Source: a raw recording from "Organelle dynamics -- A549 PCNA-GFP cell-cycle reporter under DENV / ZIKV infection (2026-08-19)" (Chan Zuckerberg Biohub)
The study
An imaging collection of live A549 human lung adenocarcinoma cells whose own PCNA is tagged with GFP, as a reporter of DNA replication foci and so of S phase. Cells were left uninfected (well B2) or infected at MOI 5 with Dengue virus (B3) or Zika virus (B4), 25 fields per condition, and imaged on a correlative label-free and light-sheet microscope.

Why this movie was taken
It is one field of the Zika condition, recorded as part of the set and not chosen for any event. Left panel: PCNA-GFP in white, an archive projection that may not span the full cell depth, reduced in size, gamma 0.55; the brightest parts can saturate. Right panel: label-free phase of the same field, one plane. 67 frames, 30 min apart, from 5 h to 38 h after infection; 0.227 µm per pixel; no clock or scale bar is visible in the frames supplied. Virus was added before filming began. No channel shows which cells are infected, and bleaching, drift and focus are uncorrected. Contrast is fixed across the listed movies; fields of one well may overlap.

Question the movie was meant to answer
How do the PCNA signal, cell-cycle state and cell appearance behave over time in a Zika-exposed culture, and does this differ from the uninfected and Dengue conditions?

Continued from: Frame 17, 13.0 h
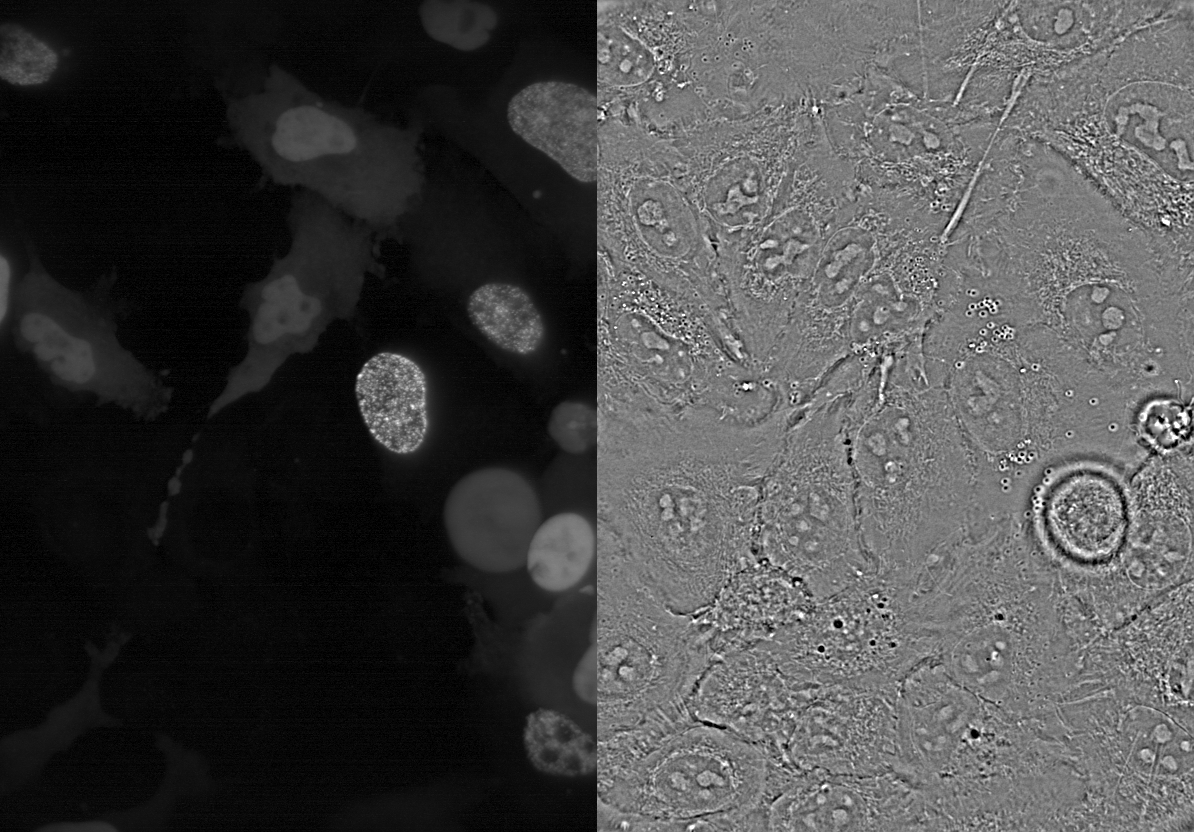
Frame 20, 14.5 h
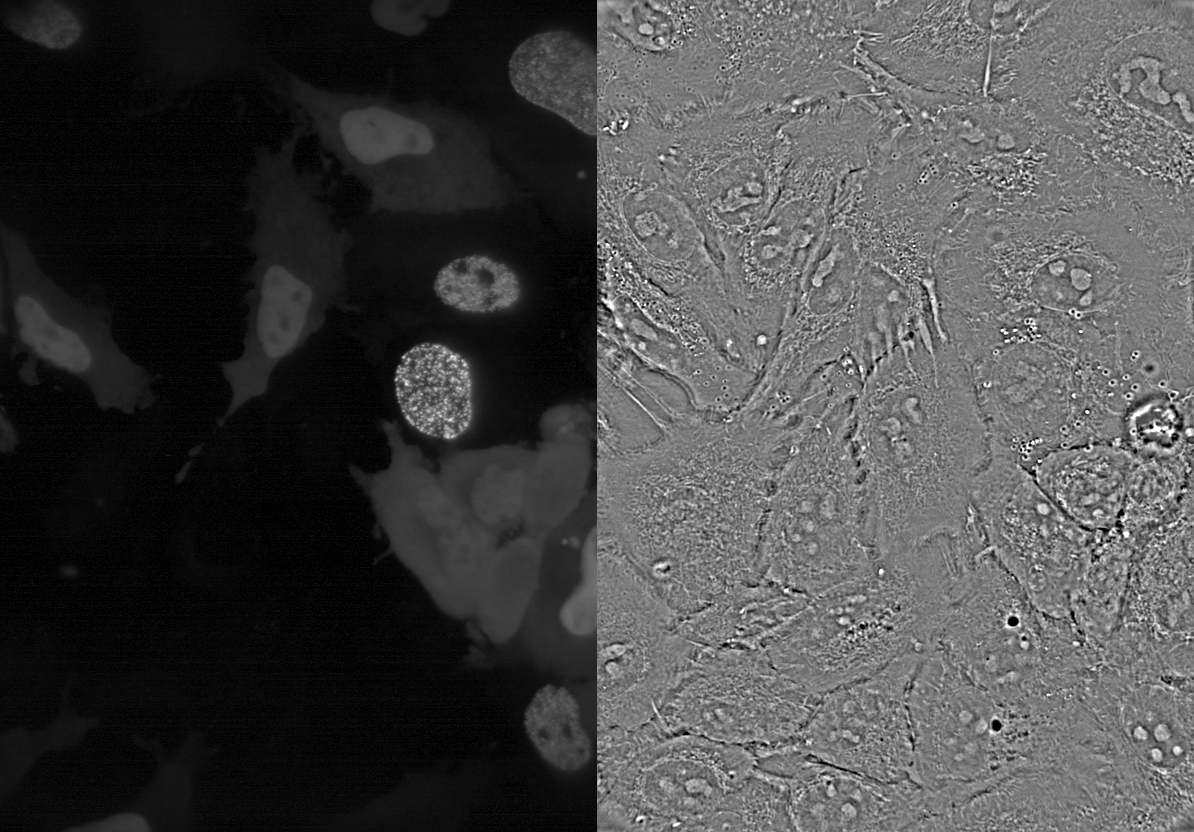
Two neighbouring cells have divided half an hour apart, one of them the binucleate cell. By 13.5 h its sphere has cleaved into two rounded daughters of unequal shape. Beside them, the bright smooth nucleus is gone and its cell is now a sphere crossed by a straight PCNA-free line, a metaphase plate seen edge-on. By 14 h this second sphere has split at right angles to that line, giving four cells. By 14.5 h all are flattening as PCNA starts to concentrate in faint new nuclei. Both divisions therefore ended in two cells; the binucleate cell's chromosomes probably shared one largely bipolar spindle, though the spindle itself is not visible and segregation cannot yet be judged.

The upper newly replicating nucleus has moved from fine to patchier foci around dark nucleoli. The oval nucleus, in S for over nine hours, now has larger, more discrete foci, approaching late S. The mid-left daughters remain smooth, in G1, and one is withdrawing its beaded tail.

A large unlabelled cell at the left lost its visible nucleoli by 14.5 h while its neighbours kept theirs, so it is probably entering mitosis. Division clearly persists, with infection still unverified.

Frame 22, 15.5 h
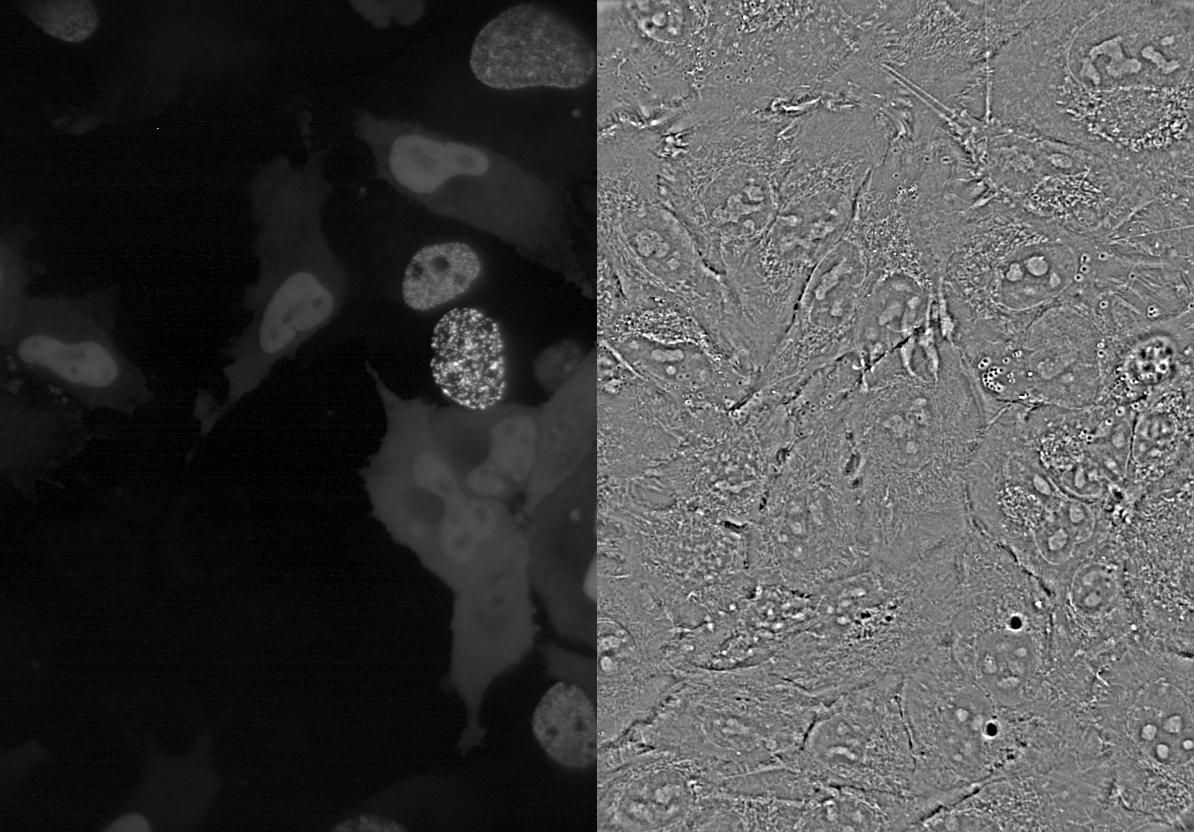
The large unlabelled cell at the left has divided, as its lost nucleoli predicted. At 15 h it is in anaphase: two parallel chromosome bars lie apart in a contracted cell held by retraction fibres. By 15.5 h it has already flattened again, presumably as two daughters, though their borders are hard to trace. Anaphase with two clean chromosome sets shows a working spindle in this cell.

The four cells from the overlapping divisions are spreading and importing PCNA. The neighbour's two daughters, one trailing a long tail, each have a single rounded nucleus. The binucleate cell's two daughters do not: one holds an elongated lobe joined to rounded ones, the other a larger nucleus with a smaller fragment, and a sharp phase border separates the two cells. Cytokinesis succeeded, but the chromosomes were probably divided unevenly or left in several groups. In other epithelial cells, bipolar and multipolar divisions of binucleate cells both often missegregate chromosomes (PMC5355243).

The oval nucleus now gathers PCNA into fewer, coarser clusters, so it has reached late S after more than ten hours. The rounded right-edge cell remains lumpy and looks smaller, favouring death over mitosis; infection is unverified.

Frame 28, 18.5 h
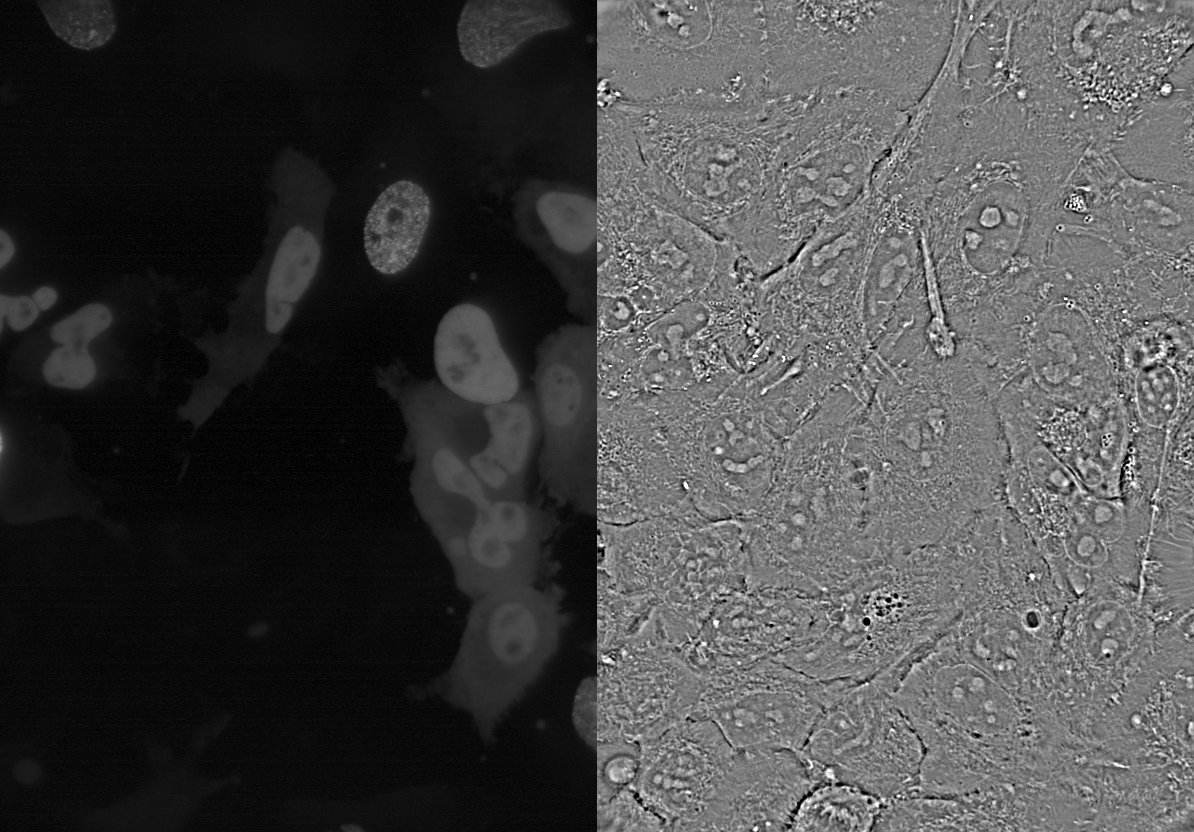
The oval cell has completed DNA replication and entered G2. Its PCNA clusters reached their coarsest at 16.5 h, shrank to scattered spots by 17 h, and were gone by 17.5 h as clamps unloaded into a smooth nucleus. Already in S at 5 h, it replicated for at least about 12 hours, but the final shutdown took under one. The nucleus above it has coarsened only slightly since entering S near 13 h.

The nuclei left by the overlapping divisions have regained PCNA. The neighbour's daughters are separate cells with one nucleus each. The binucleate cell's two daughters lie pressed together along a clear border; one has a dumbbell-like chain of lobes with a micronucleus, the other a curved nucleus with a fragment. The abnormal nuclei thus follow only the division that began with two nuclei, which favours faulty chromosome segregation over failed cytokinesis.

One mid-left daughter has a deeply lobed nucleus and its sister a creased one, perhaps deformed by cell movement. Small PCNA-positive bodies near the left edge could be micronuclei or nuclear fragments. Unlabelled cells still round up, one near the lower left at 18 h, probably for mitosis. Infection remains unverified.

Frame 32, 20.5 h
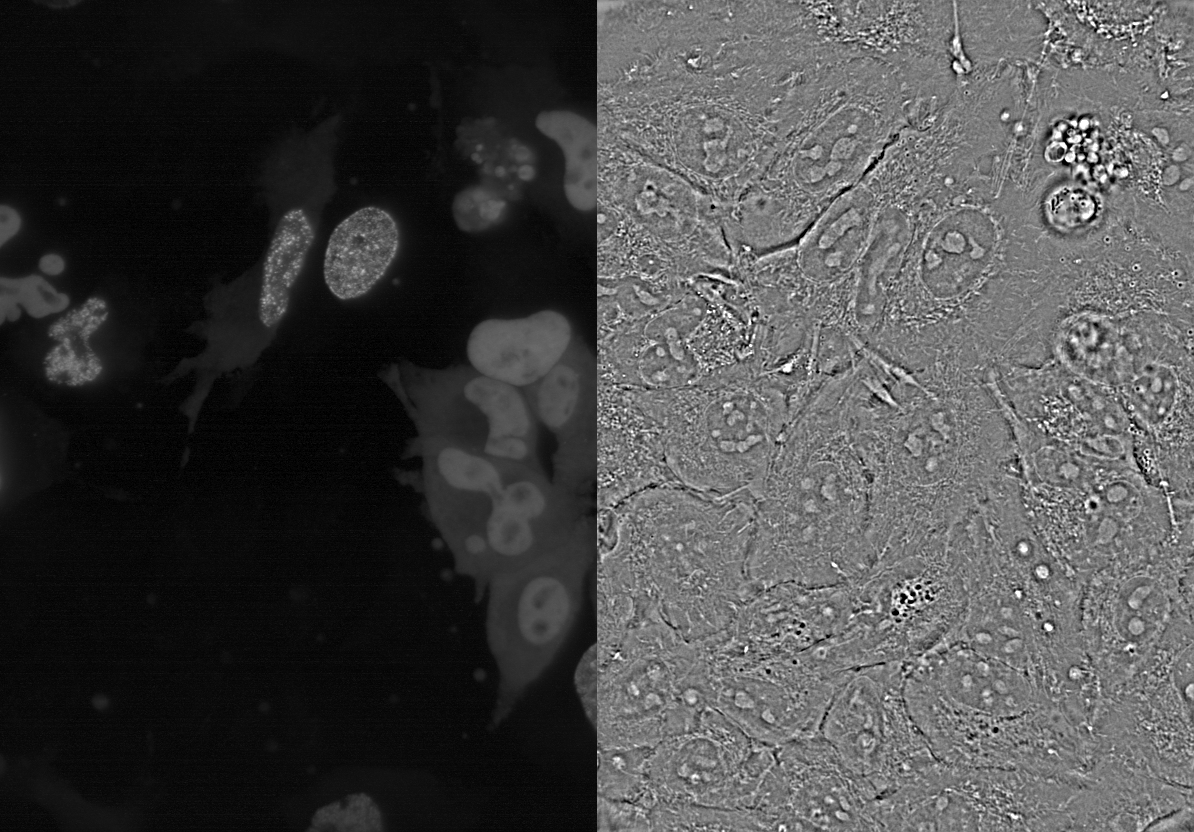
The two mid-left daughters, born near 11 h, have finished G1 and begun replicating their DNA an hour apart. PCNA is still smooth in the lobed nucleus at 19 h and fills it with bright foci by 19.5 h, while the creased sister does the same between 20 and 20.5 h. G1 therefore lasted roughly 8.5 and 9.5 hours, so neither nuclear distortion nor Zika exposure blocked S-phase entry here.

At the upper right, a labelled cell has broken into a cluster of blebs by 19.5 h, with PCNA-GFP in separate rounded bodies. It is the daughter born at the top near 11 h: its smooth nucleus and PCNA-poor cytoplasmic hollows were beside the edge at 19 h, and the smooth nucleus now next to the blebs entered from outside the field. No daughters respread, so this looks like apoptosis from G1 rather than mitotic blebbing. Zika can kill cells by apoptosis (PMC6971992), but one death does not establish the cause.

The oval S-phase nucleus is still packed with foci after 7.5 hours. The G2 nucleus remains smooth but has bent, and the daughters with misshapen nuclei show no foci.

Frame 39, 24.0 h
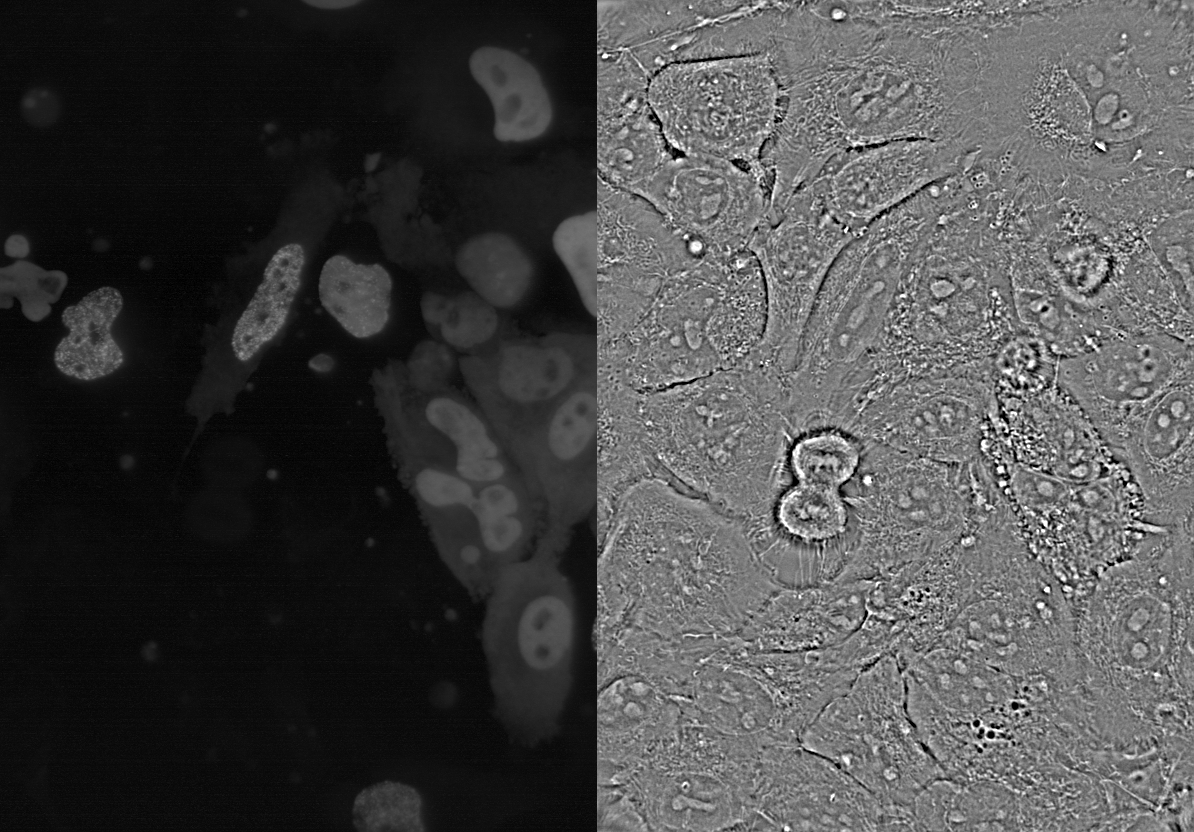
The G2 cell has reached mitosis. Its bent nucleus was compact at 21.5 h; by 22 h PCNA fills a rounded cell, showing nuclear envelope breakdown, and by 23 h daughters are rebuilding faint nuclei. G2 lasted about 4.5 hours. The oval S-phase nucleus has meanwhile lost its foci after about ten hours: dense at 22.5 h, they are a few spots by 23 h, in a nearly smooth, indented nucleus by 24 h. It never gathered the sparse, coarse late-S clusters that other nuclei showed before finishing, so whether replication is complete is uncertain. Both mid-left sisters still hold foci.

Unlabelled cells also divide: one cleaving at 22 h and respread by 23 h, one near the upper left at 22.5 h, and a central one cleaving at 24 h.

The blebbed upper-right cell has gathered into one sphere that still holds PCNA at 24 h but has neither respread nor divided, so it is probably dying with its membrane still intact. The two cells with misshapen nuclei have pulled in their shared outer edges, now beaded and granular, while their nuclei stay intact and without foci ten hours after mitosis. That suggests stress rather than mitotic entry, but a Zika effect is unproven.

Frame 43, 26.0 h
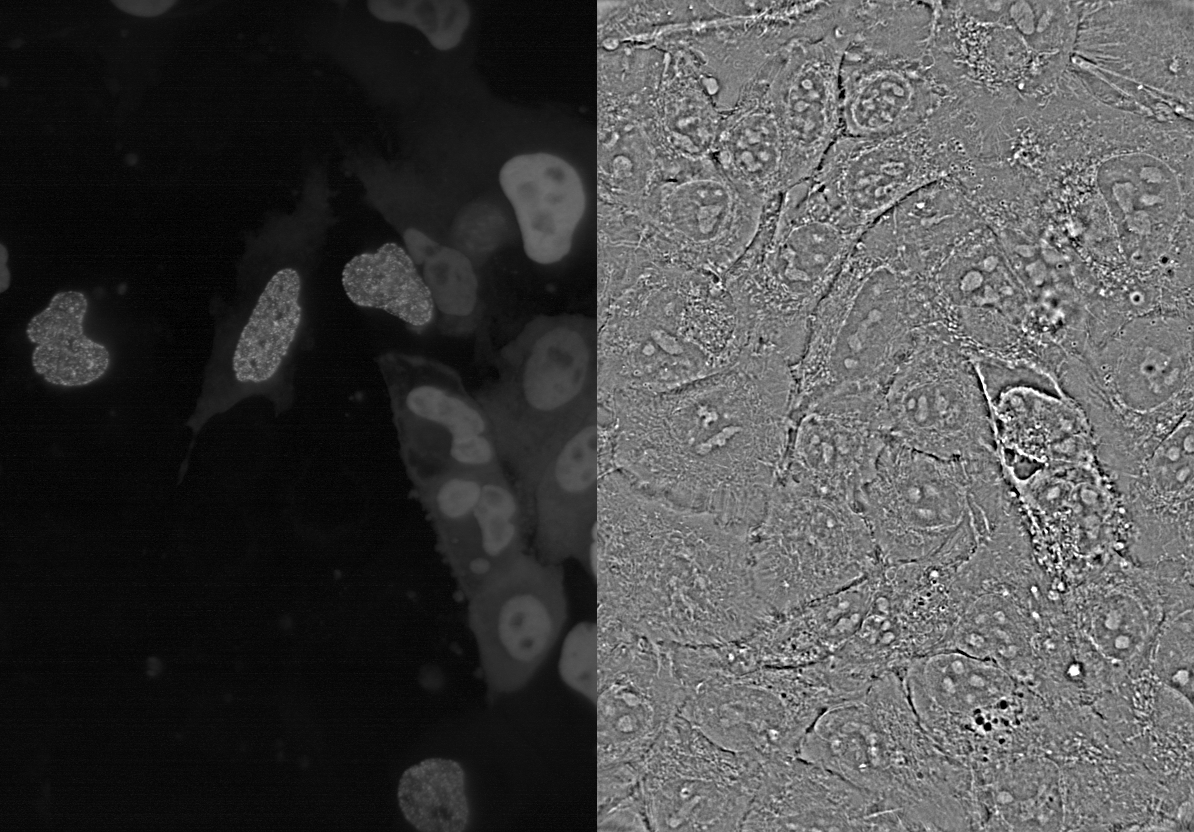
The indented PCNA nucleus has regained replication-like foci. They were at their faintest at 24.5 h, return as scattered spots at 25 h, and fill the nucleus by 26 h, while neighbouring nuclei stay sharp, so focus is not the cause. The same group of nucleoli is visible throughout and no mitosis intervened, so this is one nucleus that dispersed its PCNA and reloaded it. A new S phase from G1 does not fit. An S phase that stalled before its late stage and then resumed fits best; re-replication or PCNA recruitment to repair sites cannot be excluded.

Both mid-left sisters remain packed with foci, about six hours into S. A right-edge nucleus shows coarse late-S clusters at 25 h and is smooth by 25.5 to 26 h, an ordinary finish. Unlabelled cells still divide: the central cleaving pair flattens by 24.5 h, and two upper cells split at 24.5 and 25.5 h, then respread with clear nucleoli.

The two cells with misshapen nuclei are deteriorating. The upper one retracts from its edge by 25.5 h and has PCNA-poor hollows in its cytoplasm by 26 h, probably vacuoles or thinned regions; all their nuclei are intact. The nearby sphere loses most of its PCNA signal by 26 h amid granular remnants, favouring death. Zika could contribute to either.

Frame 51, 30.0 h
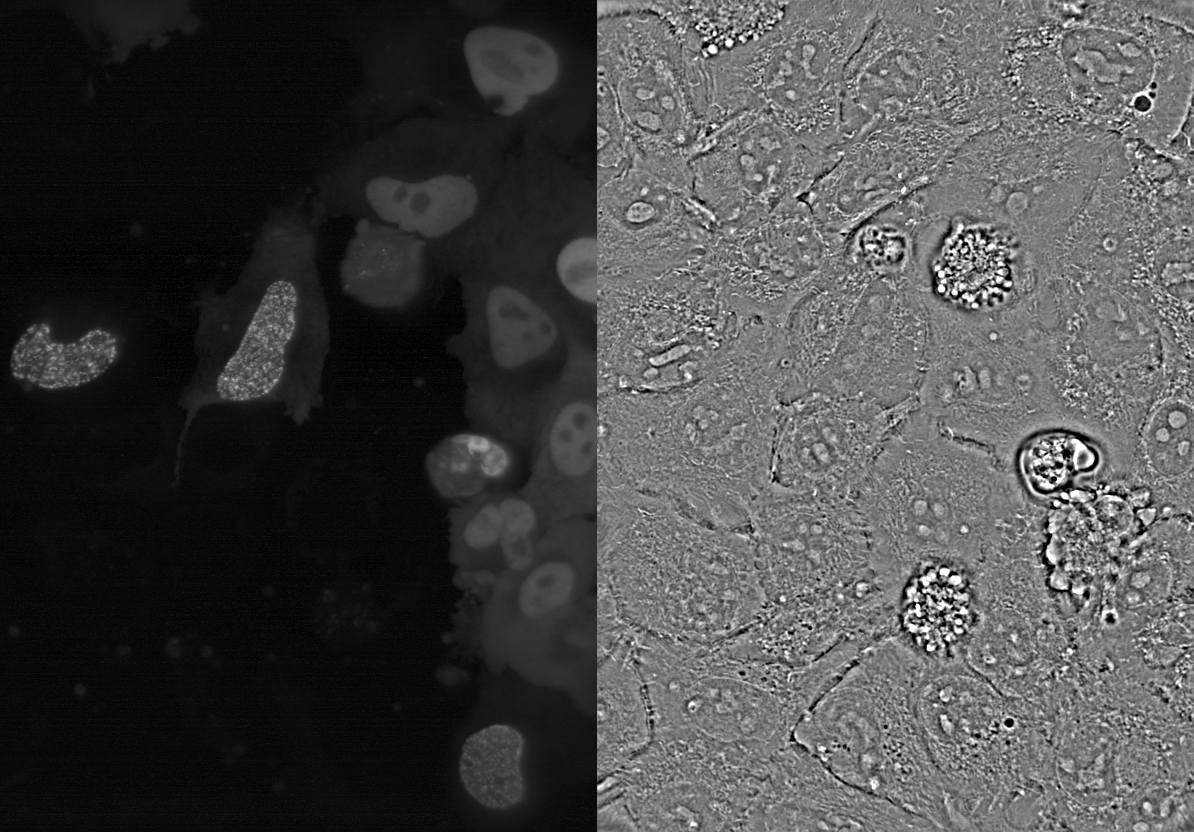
Cell death is now spreading through the Zika-exposed culture while some survivors keep replicating and dividing. The indented nucleus lost its regained foci between 26.5 and 27.5 h, leaving smooth PCNA with a few pinpoints. By 29.5 h its cell had collapsed into blebs, with PCNA dispersed through them, and at 30 h it is a granular sphere with no daughters, so apoptosis-like death fits better than mitosis. The return of foci lasted only about two hours and again ended without coarse late-S clusters, so replication was probably resumed and aborted; a short repair response is the alternative.

Of the two cells with misshapen nuclei, the upper dies first: it retracts and blebs by 27 h, and its nuclei compact into bright PCNA-rich caps inside a rounded body, suggesting nuclear condensation. The lower keeps intact nuclei until it starts to retract at 30 h. An unlabelled cell below centre also becomes a ball of blebs by 29.5 h.

At the right edge, the cell that finished S near 25.5 h rounds with PCNA throughout at 28 h and is respreading by 29.5 to 30 h, probably dividing. The mid-left sisters' foci are coarsening after about ten hours in S. The clustered deaths fit Zika cytopathic effect, but which cells are infected remains unknown.

